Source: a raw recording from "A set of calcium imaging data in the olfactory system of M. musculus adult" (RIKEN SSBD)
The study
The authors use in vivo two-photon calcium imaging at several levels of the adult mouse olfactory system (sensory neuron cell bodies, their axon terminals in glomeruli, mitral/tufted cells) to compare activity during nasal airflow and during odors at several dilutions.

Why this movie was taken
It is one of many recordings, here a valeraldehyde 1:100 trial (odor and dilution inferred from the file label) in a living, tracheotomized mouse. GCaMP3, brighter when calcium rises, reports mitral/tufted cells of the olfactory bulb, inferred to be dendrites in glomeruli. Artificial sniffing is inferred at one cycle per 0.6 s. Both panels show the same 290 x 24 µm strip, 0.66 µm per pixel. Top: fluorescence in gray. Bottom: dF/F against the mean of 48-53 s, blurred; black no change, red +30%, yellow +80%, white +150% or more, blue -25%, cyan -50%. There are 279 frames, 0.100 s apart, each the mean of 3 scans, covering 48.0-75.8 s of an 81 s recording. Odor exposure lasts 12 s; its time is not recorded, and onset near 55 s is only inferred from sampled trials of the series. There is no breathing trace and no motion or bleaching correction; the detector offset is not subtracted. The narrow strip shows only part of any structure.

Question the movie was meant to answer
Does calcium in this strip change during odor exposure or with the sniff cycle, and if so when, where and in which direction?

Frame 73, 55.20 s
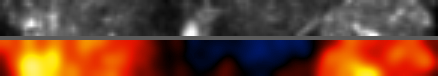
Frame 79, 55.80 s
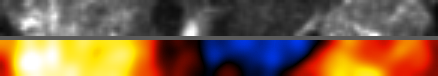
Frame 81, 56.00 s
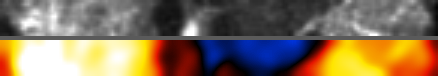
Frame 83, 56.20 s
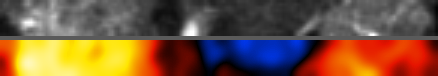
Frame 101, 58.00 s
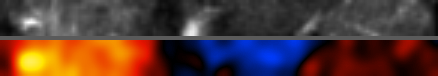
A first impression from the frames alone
The airflow-following glomerular patch is the one suppressed by odor, to below its airflow troughs. Seen: before odor this patch cycles about every 0.6 s. From about 55.5 s it misses its peaks and stays 10-15% below its mean for about 12 s, then is released when the far-end pulses stop. The deficit fills nearly the same outline as the earlier airflow signal and goes deeper than the usual 5-10% troughs. Losing only the phasic airflow input should leave the patch near its troughs, so some tonic calcium also seems to be removed. Per the notes, three repeat trials agree. Inference: either odor reduces the tonic and airflow-driven output of the sensory axons (receptor antagonism or presynaptic inhibition), or interneurons recruited by neighbors silence the tufts. The suppression persists while the neighbor beyond the oblique process adapts almost fully, so that neighbor's excitation does not set its size.

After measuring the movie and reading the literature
Odor damps one glomerulus's response to airflow
In four of four recordings of one spot in a mouse's smell center, a cluster of nerve endings that pulses with each puff of air through the nose falls below its resting level for 12 seconds while an odor excites its neighbors, its pulses shrinking to a third to a half but keeping nearly the same beat.

What could not be tested comes first: there is no blank, dilution, axon recording or receptor block, and one glomerulus in one field was counted. The suppression is seen; its cause is not.

A central glomerular patch pulses with the artificial sniff before odor, at about 1.65 Hz and 14% of its resting fluorescence in trial 26. When valeraldehyde excites the glomeruli on both sides, the patch falls within 0.3-0.7 s. In 4 of 4 trials its mean drops (-25, -18, -13.5, -12.5%) and its troughs go below the pre-odor troughs, and it rebounds on release. Only in trial 26 do most odor frames (81%) lie below every pre-odor frame; the others reach 32-47%. Drift is small through odor in trials 27 and 30, which agree. The deficit map follows the airflow map (r = 0.69-0.86) better than brightness. Strip excerpting, 3-scan averaging and smoothing could not plausibly make a 12 s deficit.

Three parts of the reading need correction. First, the peaks are not lost: they persist at 0.33-0.49 of their size in 4 of 4, lagging by 6-13 degrees (CI excludes zero in 1 of 4), and 95-98 degrees behind the left glomerulus, so they are not just its scattered light. Second, a floor below the troughs does not show tonic loss, because the indicator does not relax fully between sniffs. The time constant needed for phasic scaling alone is 0.20-0.28 s, and neighbor decays bound it at about 0.23-0.38 s. Pulse ratio predicts deficit over 16 windows (r = 0.81), but tau was chosen after the fact and late windows of trials 27 and 30 miss by 5-6 points. Tonic loss remains possible. Third, the right neighbor's adaptation does not exclude it as a cause: the deficit shrinks as its response does in 3 of 4 trials, with trial 29 opposite, and the left neighbor stays at +121 to +176%. Shared decline over time confounds this.

Receptor-level and interglomerular inhibition are about equally likely. A flow change at valve opening is uncontrolled.

Odor suppression of mitral/tufted glomeruli is well known. The nearest paper opened, PMC8059884, finds it usually accompanied by reduced glutamate. Others show it beside excitation (PMC11908152), surviving GABA-B block (PMC8578712), and permitted by airflow-driven basal activity (PMC13116878). What is left is modest: at single-sniff resolution one suppressed glomerulus has its airflow pulses scaled, not abolished. The likely source, Iwata et al. 2017, could not be opened and may plot this trace in Fig. 5 or S5.

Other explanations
1. Receptor-level inhibition or antagonism of these sensory neurons (about 0.4). For: airflow gain scaled with phase nearly kept; suppressive M/T calcium usually comes with reduced glutamate (PMC8059884). Against: no axon data; deficit varies with neighbor excitation (below).

2. Interglomerular inhibition of tufts or external tufted cells (about 0.4). For: deficit tracks the right neighbor's response across 16 windows (r = -0.79) and within 3 of 4 trials (-0.97, -0.99, -0.74), and falls with both neighbors across trials; rebound; M/T suppression survives GABA-B block and is abolished by APV+NBQX (PMC8578712). Against: trial 29 has the opposite sign (+0.67); all decline together with time, so adaptation is confounded.

3. GABA-B presynaptic inhibition of sensory axons (about 0.1). PMC8578712 found M/T suppression largely not GABA-B dependent.

4. Separate tonic loss in addition to phasic loss (about 0.25, compatible with 1-3). Needed only if decay is faster than about 0.2-0.27 s.

5. Motion, offset, bleaching or hemodynamics (about 0.05). Low-drift trials agree and neighbors rise. Local blood-volume change is not strictly excluded.

6. Airflow change when the odor valve opens (about 0.05-0.1). Untested; it could weaken airflow pulses without any odor effect.

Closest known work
Nearest: PMC8059884 (passages opened): dual glutamate and calcium imaging of M/T tufts. Same: odor-evoked suppression below baseline in some glomeruli, usually with reduced glutamate, attributed to adaptation, receptor inhibition or lost external tufted drive. Differs: in the passages read, no measurement of the airflow-locked component before and during suppression. Left as new: only that the airflow pulses of a suppressed glomerulus are scaled rather than abolished, n = 1 glomerulus.

PMC13116878 (opened): basal activity partly airflow-driven, said to permit graded decreases to odor ('Inhibited-glomeruli'). Nearly the present idea. Differs: basal map, no single-cycle data.

PMC8578712 (opened): suppressed M/T tuft GCaMP6f signals persist after GABA-B block and are eliminated by APV+NBQX. Differs: pharmacology, different odorants.

PMC11908152 (opened): M/T glomeruli excited and suppressed in the same field, suppression growing with excitation, modelled by interglomerular inhibition. Differs: awake, 1.2-s windows, no sniff-cycle analysis in the passages read.

PMC7335155 (opened): inhibitory responses and antagonism in sensory neurons; cites Inagaki et al. 2020 (not opened).

PMC7378796 (opened): sniff locking in sensory and projection neurons; decay about 150 ms quoted for GCaMP6f.

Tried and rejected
- Drift as the cause: rejected, low-drift trials 27 and 30 agree.
- Offset as the cause of the deeper floor: rejected.
- Residual pulses as scattered light from the left glomerulus: rejected as sole source, phase differs by 95-98 degrees.
- Exact phase preservation (my first reading, at an assumed 1.667 Hz): narrowed. With jointly fitted frequency there is a 6-13 degree lag.
- Floor below trough as proof of tonic loss: rejected as a necessary inference.
- Neighbor adaptation as proof against lateral inhibition: rejected, deficit shrinks with the right neighbor in 3 of 4 trials.
- Display processing as the cause: the strip excerpt, 3-scan averaging and light smoothing cannot plausibly create a 12 s deficit or a stimulus-bound change in pulse size, though 0.1 s sampling blurs fast pulses and limits lag precision. Blur in the dF/F panel was avoided by using the gray panel. The strip may miss the rest of the glomerulus.
- Trial 25 as a control: not in the list.
- First registration script failed, rerun.
- Published in vivo GCaMP3 decay: search gave nothing usable, so tau was bounded from the data.

